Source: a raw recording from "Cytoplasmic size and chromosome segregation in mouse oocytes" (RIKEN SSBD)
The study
The authors artificially halve or double the cytoplasm of mouse oocytes, film controls alongside, and ask whether cytoplasmic size affects the acentrosomal spindle and the chromosomes during meiosis I.

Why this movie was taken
It is one of many raw recordings made to compare oocytes of different cytoplasmic size. Whether this oocyte is halved, doubled or a control was not recorded, nor was its stage at the first frame. It was not chosen for what it shows and may be uneventful. Left panel: confocal fluorescence, a maximum projection of 11 planes 4 µm apart, so depth is lost. Green (EGFP channel) is probably spindle microtubules and magenta (mCherry channel) probably chromosomes; both are inferred, as the archive names no markers. Right panel: transmitted light, middle plane only. 0.119 µm per pixel, field 53 µm; 199 frames about 5.03 min apart, 0 to 995.1 min. Images are smoothed, gamma 0.8, with fixed contrast per channel; bleaching is uncorrected. Thirteen frames are missing and black. Jumps of the whole field are probably microscope re-centring.

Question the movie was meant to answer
How do the green and magenta signals change in arrangement, shape and position over time in this oocyte?

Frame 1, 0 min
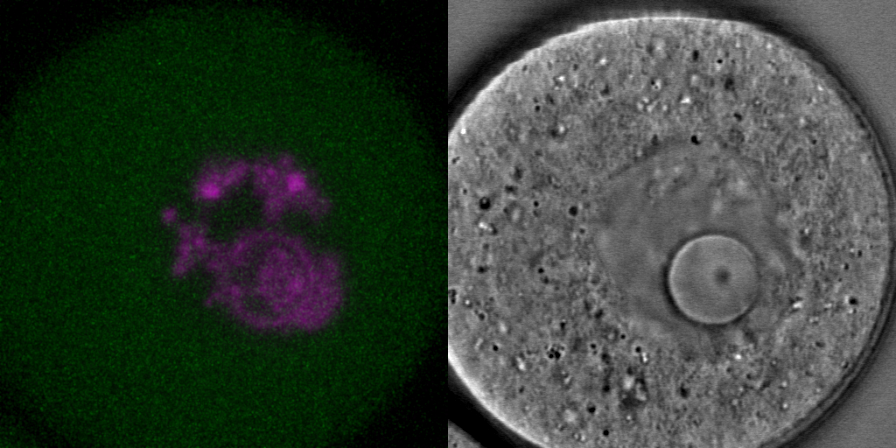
This is a fully grown mouse oocyte held at, or just leaving, prophase I arrest. Its chromosomes are paired homologues joined by crossovers, and they lie in a large nucleus, the germinal vesicle. On resumption of meiosis, known from other work, Cdk1 activation breaks down the envelope and the chromosomes condense. Microtubules then nucleate around them from many organizing centres without centrioles and sort into a bipolar spindle. That spindle aligns the bivalents, moves to the cortex and expels one chromosome set in a small polar body. The study asks whether cytoplasmic volume alters how well this works.

Here the nucleus is still recognisable as a smooth, granule-free region with one prominent nucleolus. The probable chromosome marker forms a faint rim around the nucleolus, with patches and brighter foci across the nucleus, so individual condensed bivalents are not yet resolved. The probable microtubule reporter is diffuse through the cytoplasm, with no asters or spindle, and about a fifth dimmer over the whole nucleus. The envelope therefore probably still keeps it out, despite the soft, irregular nuclear outline. The cell measures about 57 µm across, below the usual 70–80 µm and roughly half the volume of a 72 µm oocyte. That would fit a halved oocyte, though its treatment is unrecorded.

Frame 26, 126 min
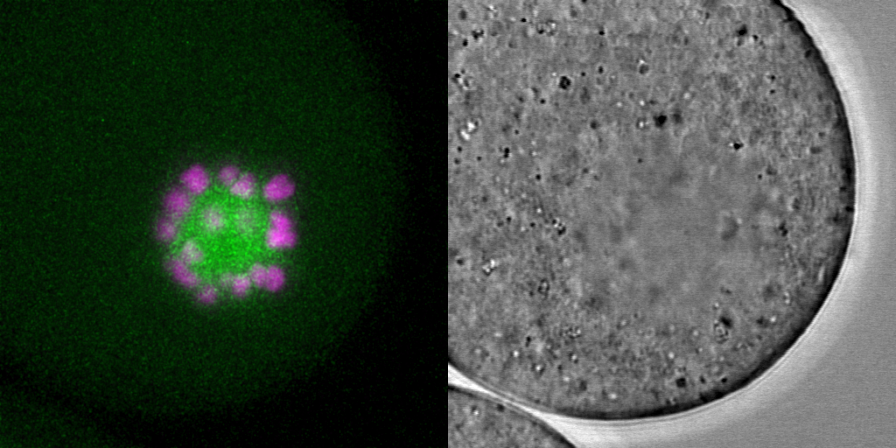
The oocyte has resumed meiosis and built an apolar ball of microtubules, with its chromosomes carried on the surface. Envelope breakdown probably came at 10–15 min: the reporter, kept out of the nucleus until 10 min, had evened out by 15 min, and nucleolus and nuclear border had vanished from the imaged plane by 20 min while the chromatin tightened into bright threads. Microtubules first appeared beside the chromosomes at 35–40 min, more on one side. By 60 min the chromosomes had drawn into a compact, horseshoe-shaped cluster about 13 µm across, with polymer inside and around it.

Between 60 and 85 min this cluster opened into separate rounded bodies, probably bivalents. The microtubule mass stayed about 16 µm wide but filled in and brightened at its core, so the bivalents were probably carried outward along or through it rather than spread by a widening ball. The fainter bodies over the ball probably sit on its upper or lower face. From 85 to 126 min the bivalents edged further out, their mean projected distance from the centre rising from about 5.5 to 6.3 µm. In other mouse oocytes, kinesin-5 sorting within a spherical spindle lets chromosomes travel over its surface toward the future equator (PMC12457643). No clear poles or equatorial plate are evident yet, as expected of early prometaphase.

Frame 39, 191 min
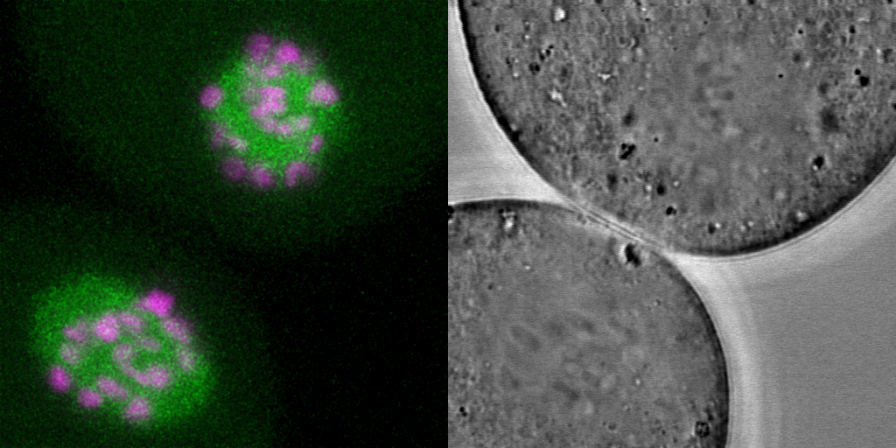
The first oocyte remains in prometaphase with no clear poles; its microtubule mass barely grows, about 16–17 µm across throughout, but its chromosomes rearrange. Between 126 and 176 min the bivalents increasingly lined the rim, leaving the middle almost free of chromatin. Because depth is collapsed, a spherical shell should still show bodies over the centre, so this ring probably represents a belt around the ball, like the prometaphase belt described in other mouse oocytes (PMC12457643). From 181 min bivalents reappear over the middle, and by 191 min about a third of the chromatin signal lies within 4 µm of the centre. They may be entering the spindle as motors and kinetochore attachments pull them inward, or the belt may be tilting.

A neighbouring oocyte enters view as the field shifts. Its microtubules, about 23 by 15 µm, extend past the chromosomes on two opposite sides, suggesting emerging bipolarity, although its bivalents remain scattered rather than aligned in a plate. It appears further along, but its history and treatment are unknown.

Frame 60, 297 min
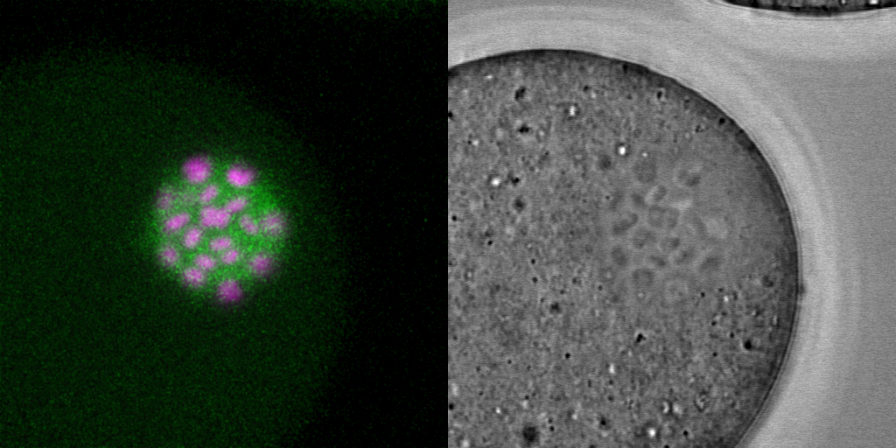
The neighbouring oocyte, which the field now follows while the first drifts out, has probably gathered its bivalents into a broad, loose plate that we now view nearly face-on. At 191–226 min its spindle still extended past the chromosomes on opposite sides. Its projected length then falls gradually, from about 23 to 18 µm, while its width stays 15–16 µm. By 281–297 min about 18 separate bodies, close to the 20 bivalents expected, spread over a round patch about 16 µm wide. Many of them are also distinct in the single transmitted-light plane, which favours a sheet over a ball. The spindle axis has thus probably turned toward the viewer, by rotation of spindle or whole cell, though spindle shortening could contribute. The 191-min scatter may partly reflect tilt. No homologue separation is evident, so this is probably late prometaphase, with kinetochore and chromosome-arm forces still aligning bivalents.

The first oocyte may also be becoming bipolar. At 206 min its bivalents form a ragged band with microtubules doming beyond both sides, probably a belt glimpsed side-on. From 211 min the mass looks round again, with two central rows of bivalents at 241 min and others peripheral. The axis has probably tilted back, and its alignment is unresolved.

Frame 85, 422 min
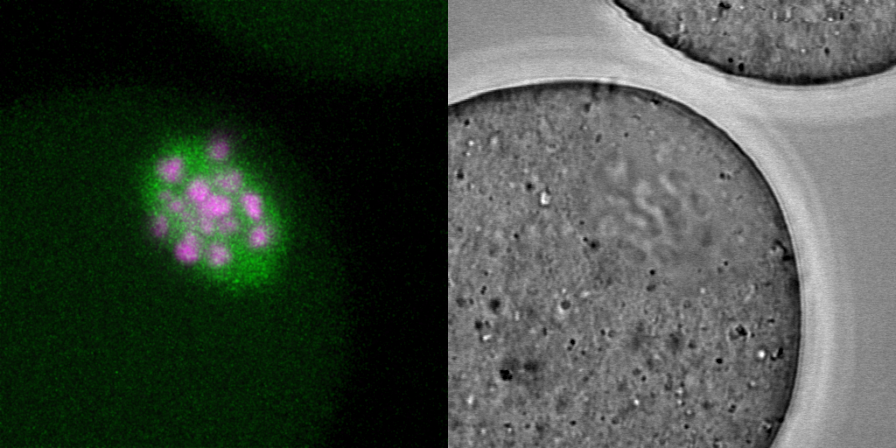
The neighbouring oocyte holds a bipolar spindle whose axis swings relative to the viewer, and it has not begun to separate its homologues. Through 362 min the bivalents are still seen nearly face-on. At 382 min the spindle lies side-on, a broad barrel roughly 23 by 15 µm, with microtubules extending to both sides of a loose chromosome band. It appears face-on again at 402 min and oblique by 422 min. This supports the earlier reading that tilt, rather than shortening, hid the poles. Cytoplasmic or actin-driven forces may pivot the spindle, or the whole oocyte may roll; the reshuffling granules do not distinguish these.

The side view shows imperfect congression: the band is ragged, with at least one bivalent displaced toward a pole. Attachments are probably still being corrected, in late prometaphase or early metaphase. The spindle is already eccentric, its near side only about 3–4 µm from the cell's projected edge, and its centre creeps just 2 µm closer. When seen side-on, its long axis runs nearly parallel to the neighbouring cortex, so neither pole leads toward it.

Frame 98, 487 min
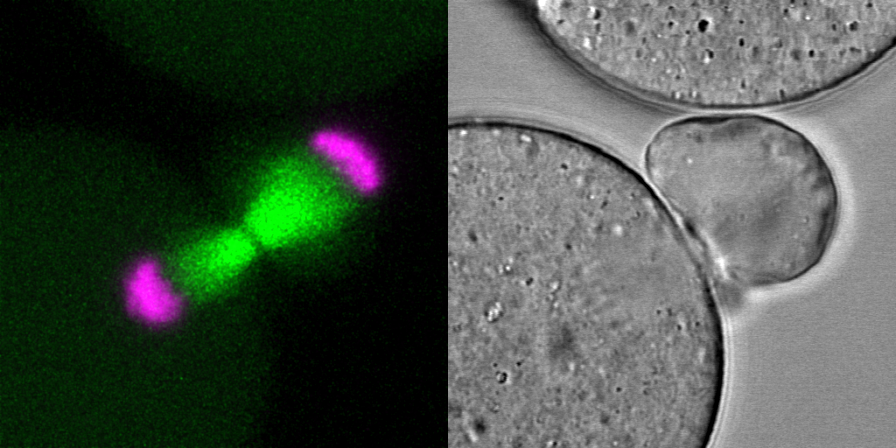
The second oocyte turns its spindle toward the cortex as it completes homologue segregation, and is budding off its first polar body. At 432 min a side-on barrel spindle, lying parallel to the nearest cortex, holds bivalents stretched along its axis, consistent with biorientation under tension. At 467 min smaller, more numerous bodies spread along that same axis, probably homologues just parting, and the cell surface bulges over the spindle. By 472 min two sets lie about 21 µm apart on an axis turned by about 65°, now pointing into a bud 18–19 µm wide. The spindle keeps its place around the cell's rim, so rolling within the image plane cannot explain the turn, though tilt may contribute. In other mouse oocytes, Cdk1 inactivation at anaphase triggers F-actin that drives the spindle into the cortex; whether meiosis I spindles start parallel and rotate is debated (PMC6168559).

The sets reach 25 µm apart at 477 min, with no laggard visible, and about 28 µm at 487 min. Anaphase is fast after hours of alignment. In other work, APC/C activates separase, which cuts arm cohesin but spares centromeric cohesin, so sister chromatids travel together. By 487 min each set has compacted and the midzone microtubules have brightened and narrowed to a waist at the oocyte–bud boundary, probably squeezed by an actomyosin ring; they still cross it, so abscission is incomplete. The polar body has few granules, probably because the spindle region excludes organelles.

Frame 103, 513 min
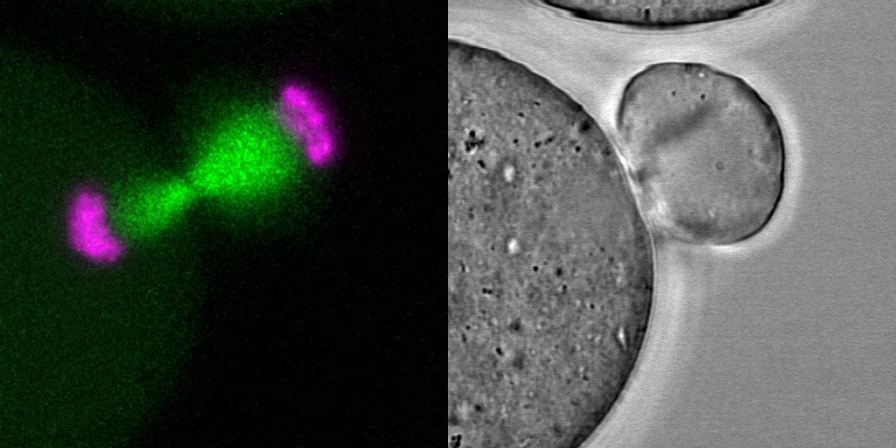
The second oocyte has finished pulling its homologue sets apart and is now in a slower cytokinesis phase, with the polar body still tethered by midzone microtubules. The two chromosome sets stay about 28–29 µm apart throughout, so spindle elongation had essentially ended by 487 min. Each set remains a dense plate. In other mouse oocytes, chromosomes stay condensed and enter meiosis II without an interphase nucleus.

Microtubules still taper to a waist at the oocyte–polar body boundary, which narrows from about 6 to 4 µm. A thin dark gap there in some frames may mark a protein-dense midbody that excludes the reporter. The oocyte-side bundle loses about a third of its signal while the polar-body half changes by less than 5% and stays broader. Bleaching should dim both halves, so midzone polymer is probably being disassembled or redistributed on the oocyte side. Abscission is not evident.

The polar body, lobed and briefly pointed at its base around 493 min, has rounded to about 21 µm, probably as cortical contractility evens out. No zona pellucida is visible to confine it. The spindle axis swings and partly returns, probably because the cells roll.

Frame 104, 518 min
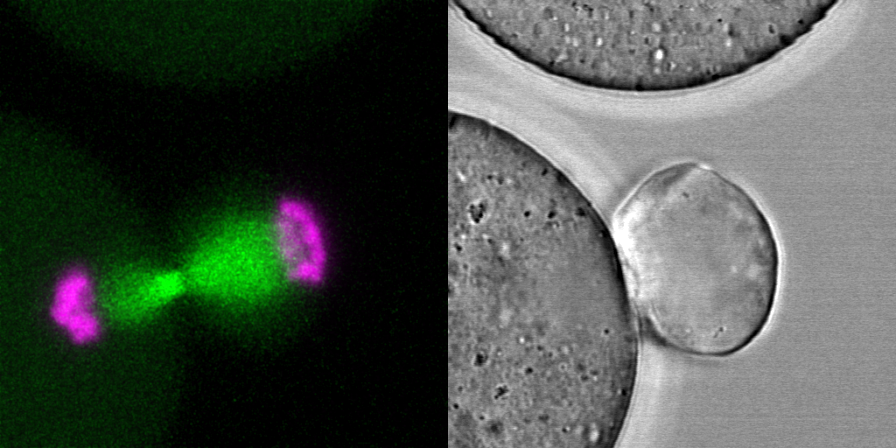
The second oocyte is still in late cytokinesis, with its central spindle tapering into a narrow bundle beside the division site. On the oocyte side, the probable microtubule reporter is brightest in a short stub against the waist, with weaker polymer fanning back toward the chromosomes. A similar stub was already present up to 508 min and only dimmed at 513 min, so its brightness fluctuates, probably with tilt, and need not mean fresh compaction into a midbody. The polar-body half remains broad and diffuse. A thin dark gap still separates the two, as expected where packed midbody proteins exclude the reporter. The waist stays about 4 µm wide, so constriction hardly advances in these five minutes.

The chromosome sets stay about 28 µm apart, so the spindle is not elongating further. The polar-body set looks like an open arc or ring with a paler centre, probably a plate with peripheral chromosomes turning obliquely into view, not decondensing. The axis has pivoted about 10°, again consistent with rolling. Abscission is still not evident.

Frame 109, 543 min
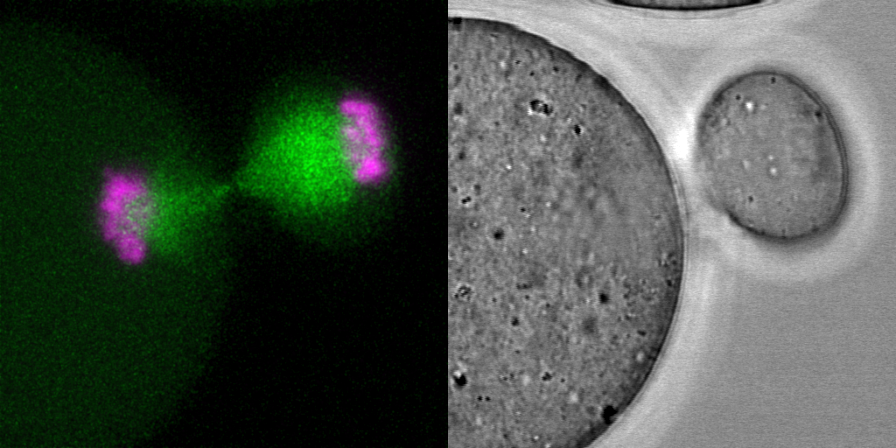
The second oocyte is dismantling the central spindle on its own side, leaving a faint, thin microtubule link to the polar body. The bright stub beside the waist dims at 523 min and does not recover its full brightness, and the waist narrows from about 4 µm to a thread by 543 min. By 538–543 min the remaining oocyte-side polymer is strongest nearer the chromosomes than the waist. Midzone bundles are probably depolymerising while chromatin keeps or nucleates microtubules, perhaps an early step toward a meiosis II spindle, though no new spindle is recognisable. The polar-body half stays broad, with almost unchanged total signal, so bleaching alone does not explain the loss.

Both chromosome sets remain condensed, about 28–29 µm apart. The oocyte's set looks wider, probably turning obliquely as the cells roll. The polar body looks detached in transmitted light, but that single plane may miss the bridge, so abscission remains unproven.

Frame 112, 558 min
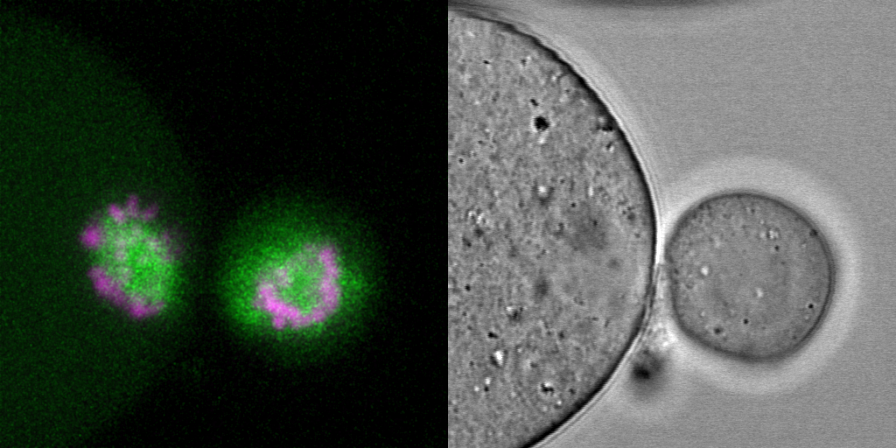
The second oocyte has lost its visible microtubule link to the polar body and is probably starting to build a meiosis II spindle. The taper present at 543 min is gone by 553 min. On the oocyte side, polymer instead gathers at the chromosomes, and by 558 min it forms a compact, brighter mass about 14 by 10 µm, ringed by small chromosome bodies. This resembles the chromosome belt of meiosis I and supports my earlier guess that chromatin was nucleating new microtubules.

Tilt also contributes: both chromosome sets now appear as open rings, and their projected separation falls from about 29 to 21 µm. Viewing obliquely could place old polymer over the chromosomes, but would not readily explain its brightening in a maximum projection. No poles are evident yet.

In the polar body, microtubules have spread diffusely around still-condensed chromosomes, with no organised spindle. It has rounded and rests against the oocyte; abscission is likelier, but a thin bridge could lie outside the imaged planes.

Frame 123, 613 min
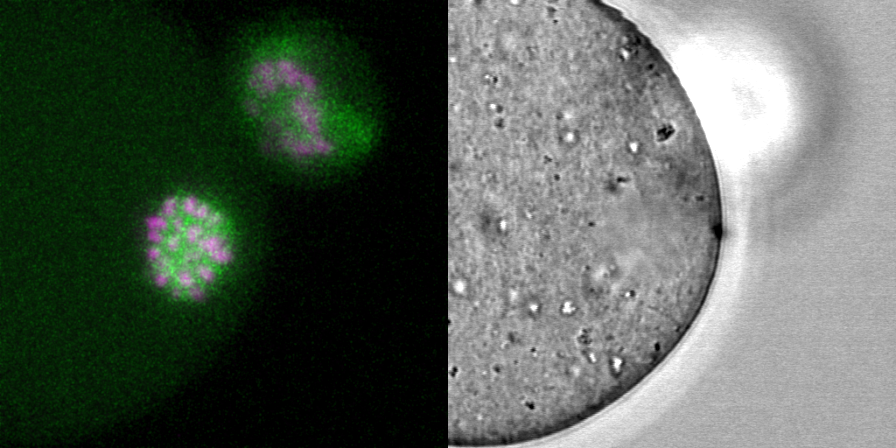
The second oocyte has built a bipolar meiosis II spindle and drawn its chromosomes toward the middle, strengthening the 558-min interpretation. Its microtubule mass stretched from 14 to about 18–19 µm by 563 min, with chromosomes still scattered along it. By 583–588 min most form a broad central band with polymer extending beyond both sides, though a few outliers remain at 583 min; the spindle then settles at about 16–17 µm. Elongation thus came within about 20 min of the last visible bridge and the band about 25 min later. In other mouse oocytes, meiosis II spindles become bipolar in under an hour, through pathways that do not need kinetochores (PMC7253481), so motor sorting is the likelier driver and kinetochore capture probably serves alignment.

By 613 min about 20 small bodies, matching the 20 sister-chromatid pairs expected, fill a disc 10–12 µm wide. The plate is probably seen down the spindle axis, since the polar caps vanish with no chromosome separation. The spindle stays near the cortex; metaphase II arrest is likely next but not yet shown.

In the polar body, still-condensed chromosomes loosen into irregular clumps, while microtubules remain diffuse with an eccentric patch, forming no clear spindle. Its shift out of focus probably reflects rolling, so the dimming at 613 min need not mean loss.

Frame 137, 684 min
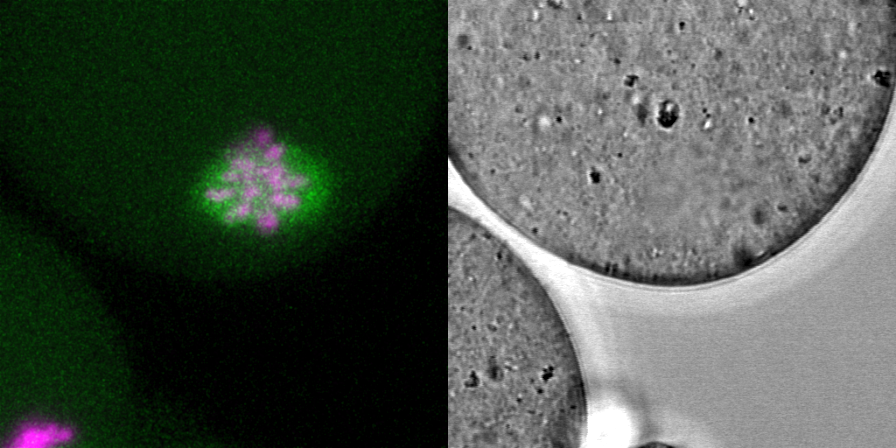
The second oocyte is holding its bipolar meiosis II spindle without separating sister chromatids. At 623–633 min the spindle is nearly side-on, about 17 µm long, with microtubules forming caps on both sides of a chromosome band 11–12 µm wide. This supports the end-on reading at 613 min. At 643 min the caps are hidden again, and by 653 min the spindle lies side-on along an axis turned about 75°, so the spindle or whole cell keeps rotating.

At 684 min about 12 µm of separate bodies still cross the spindle as a ragged band, with one near its inner edge, so alignment may be incomplete or seen obliquely. The spindle stays near the cortex in granule-poor cytoplasm. This is consistent with metaphase II arrest, which Emi2 maintains in vertebrate oocytes by restraining APC/C (PMC11811201), but the stage is unproven.

The dim polar body is last seen at 633 min, at the field edge; it probably left the field or rolled beyond the imaged depth, though loss is possible. Another cell, whose edge appears from about 643 min, carries a compact, bright chromosome mass at 678–684 min, but the field edge cuts it off, so neither its spindle nor its stage can be judged.

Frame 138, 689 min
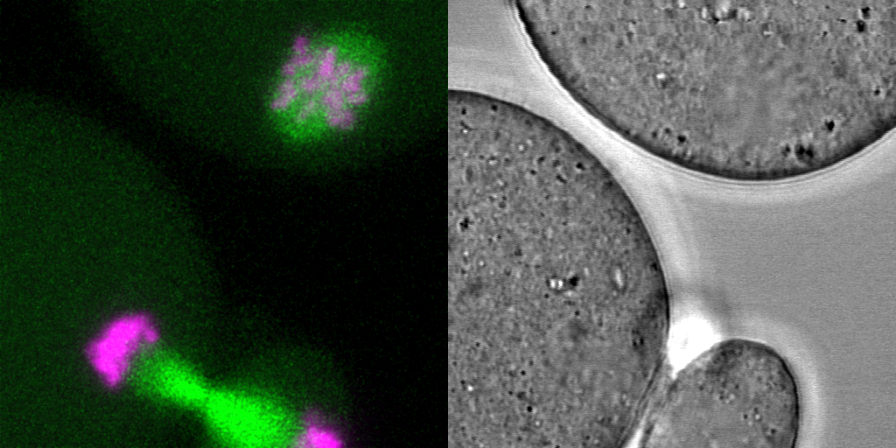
Another oocyte is now seen in late meiosis I, with its homologue sets apart and its polar body still tethered by midzone microtubules. The field has shifted to follow the cell that was cut off at 684 min. Its chromosome sets lie at least 25 µm apart, and microtubules narrow to a waist at the oocyte–polar body boundary, probably where an actomyosin ring has squeezed them. They appear continuous there, so abscission is incomplete.

The oocyte's chromosomes form a compact, curved plate about 10 µm long, with one lobe pointing toward the midzone, perhaps the rim of a cup-shaped or tilted plate. The waist is 4–5 µm wide, as in the second oocyte at about 500 min, so this division runs roughly three hours later. This cell lies on the opposite side of the second oocyte from the cell glimpsed at 623 min, so it is probably not the first oocyte returning, though continuity is unproven. Whether cytoplasmic size explains the lag cannot be told.

The second oocyte keeps a ragged chromosome band about 11 µm across, with microtubules on both sides and no sister separation, still consistent with metaphase II arrest.

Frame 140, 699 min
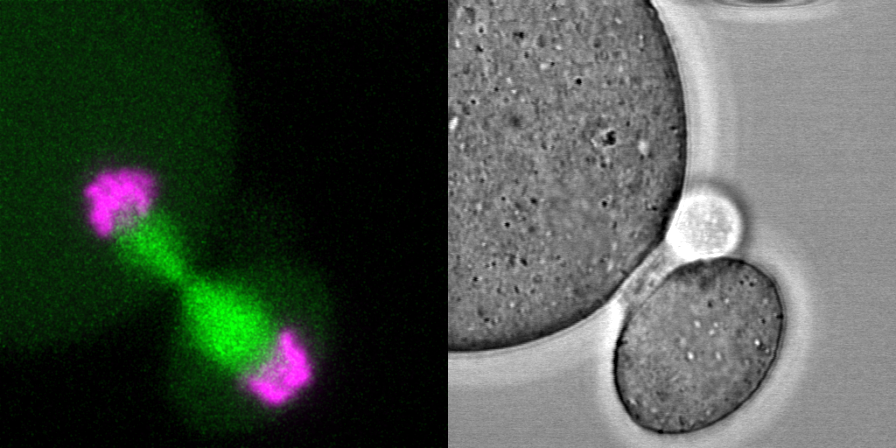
This third oocyte is in late cytokinesis of meiosis I, with its spindle no longer clearly elongating and the bridge to its polar body narrowing. Now that both homologue sets are fully in view they lie about 28 µm apart, close to the second oocyte's final separation. Microtubules at the waist become thinner and dimmer by 699 min, narrowing from about 4.6 to 3.2 µm. The oocyte-side bundle dims near the waist, but its total signal holds steady, so polymer may be shifting toward the chromosomes rather than being lost. As in the second oocyte the polar-body half is broader and holds about twice the signal; here, though, no net oocyte-side loss is seen over these ten minutes. Some polymer still reaches the waist, so abscission is not shown.

Both sets are condensed and cup-shaped, open toward the midzone.

The spindle axis pivots about 20°, and the polar body moves with it, suggesting whole-cell rolling. A refractile sphere about 9 µm wide beside the cleft shows no chromosomes and may be a cytoplasmic bleb. The second oocyte has almost left view.

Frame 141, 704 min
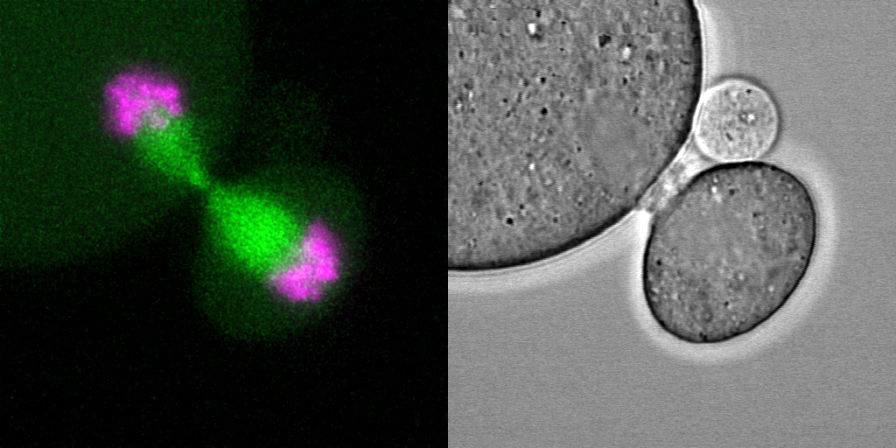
The third oocyte remains in late cytokinesis, and its bridge keeps narrowing. Its homologue sets stay about 27–28 µm apart and the spindle axis hardly turns, so elongation still appears finished. Midzone microtubules still taper to the division site, where the waist thins from about 3 to 2 µm and the oocyte-side bundle ends in a small bright tip, separated from the broad polar-body half by a faint narrow break. This resembles the second oocyte around 518 min and may be midbody packing, but that stub came and went, and tilt can sharpen such a tip. Abscission remains unproven.

Both cells now show smooth, granule-poor zones where the spindle halves lie, supporting exclusion of organelles by the spindle. They were probably brought into the imaged plane by a focus shift or roll, which could also explain the polar-body chromosomes' more lobed outline. The sphere beside the cleft is now in focus: it contains granules and perhaps faint reporter but no chromosomes, strengthening the cytoplasmic bleb or fragment reading.

